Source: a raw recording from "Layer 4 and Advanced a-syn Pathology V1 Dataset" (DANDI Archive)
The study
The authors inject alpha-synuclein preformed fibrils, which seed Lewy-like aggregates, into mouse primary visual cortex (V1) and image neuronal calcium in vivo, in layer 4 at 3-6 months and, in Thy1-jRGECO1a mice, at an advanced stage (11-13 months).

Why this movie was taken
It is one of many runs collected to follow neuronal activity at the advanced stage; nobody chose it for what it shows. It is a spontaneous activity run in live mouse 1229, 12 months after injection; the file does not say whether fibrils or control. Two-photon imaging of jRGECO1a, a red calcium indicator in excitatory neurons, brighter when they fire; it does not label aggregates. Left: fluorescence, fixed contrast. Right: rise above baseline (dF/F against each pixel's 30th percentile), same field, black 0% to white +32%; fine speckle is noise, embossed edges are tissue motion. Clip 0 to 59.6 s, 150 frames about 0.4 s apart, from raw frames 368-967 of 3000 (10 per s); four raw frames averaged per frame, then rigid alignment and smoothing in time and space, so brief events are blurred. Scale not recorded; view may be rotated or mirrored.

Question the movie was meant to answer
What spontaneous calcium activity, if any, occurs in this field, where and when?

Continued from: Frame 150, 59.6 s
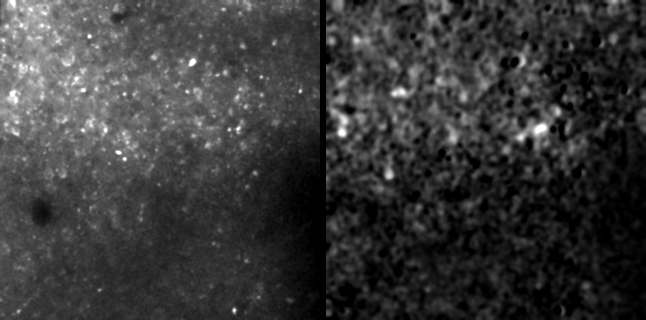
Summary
Excitatory neurons of visual cortex excite one another and receive long-range and arousal-related input. When one fires, calcium enters and jRGECO1a brightens, then halves within about 0.1-0.4 s once spiking stops (PMC6181368, PMC4846379). Here small, changing sets of neurons fired mostly out of step, many of them repeatedly. One soma burst at 0.0, 21.6, 34.0 and 54.0 s, the last time with short, probably dendritic branches, and each time while the neuropil was low. A soma near the presumed vessel burst at 4.4, 16.4 and 55.6 s, a bright-tissue cell fired in two episodes between 40 and 47 s, and a cell at the vessel's edge was raised for seconds at a time.

Around them the neuropil rose and fell across the whole field every few seconds, by 5-15% from peak to trough, most abruptly at 1.2-1.6 s and for longest near 19-20 s. Distant cells tended to join the rises. These swings are probably shared network activity and lulls: bright puncta kept the same brightness above their surroundings, and the view stayed equally sharp, which a focus change would not allow. The field falls below its baseline because that baseline is itself drawn from ongoing activity. Small sideways shifts did occur and make some faint sites uncertain.

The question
The movie answers this largely. Spontaneous activity does occur: compact, probably somatic transients recur through the minute all over the field, more often in the brighter tissue than in the dim tissue, where weak signals may be missed. The best evidence is cells that rise while their surroundings darken or stay dark (21.6, 46.0, 49.2, 54.0 s), those with a matching body in fluorescence (4.4, 16.4, 32.0 s), and the return of the same cells. Population-wide rises are likely, most clearly at 1.2-1.6 s, with more local sites active when the neuropil is high. Firing rates, exact onsets and fine synchrony cannot be read after averaging and smoothing. One run of unstated treatment says nothing about a fibril effect.

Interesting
1. Diffuse rises are repeatedly followed by field-wide lulls, and a clip from another mouse shows swings of similar size with steady puncta. In other work neuropil calcium follows the local field potential (PMC9950142) and is coherent over at least 200 µm (PMC5519560), so these may be changes of cortical state. I am confident that focus does not explain them, less so about what drives them. Record field potential, running and pupil size with the imaging.

2. One soma bursts only in the troughs, four times, while a margin cell brightens with the rises at 1.6, 20 and 50 s. Some neurons may follow the shared drive and others escape it. Four events in a minute could still be chance. Segment somata, subtract neuropil and correlate each cell with the neuropil over the full run, then silence interneurons.

3. Many bright puncta stay bright throughout without clear transients of their own. They could be lysosomal jRGECO1a, as known in this cortex (PMC4846379), lipofuscin or indicator-rich processes. Their persistence is clear; their identity is a guess. Check emission spectra and uninjected, indicator-negative littermates of the same age, then stain the tissue for LAMP1 and phosphorylated alpha-synuclein.

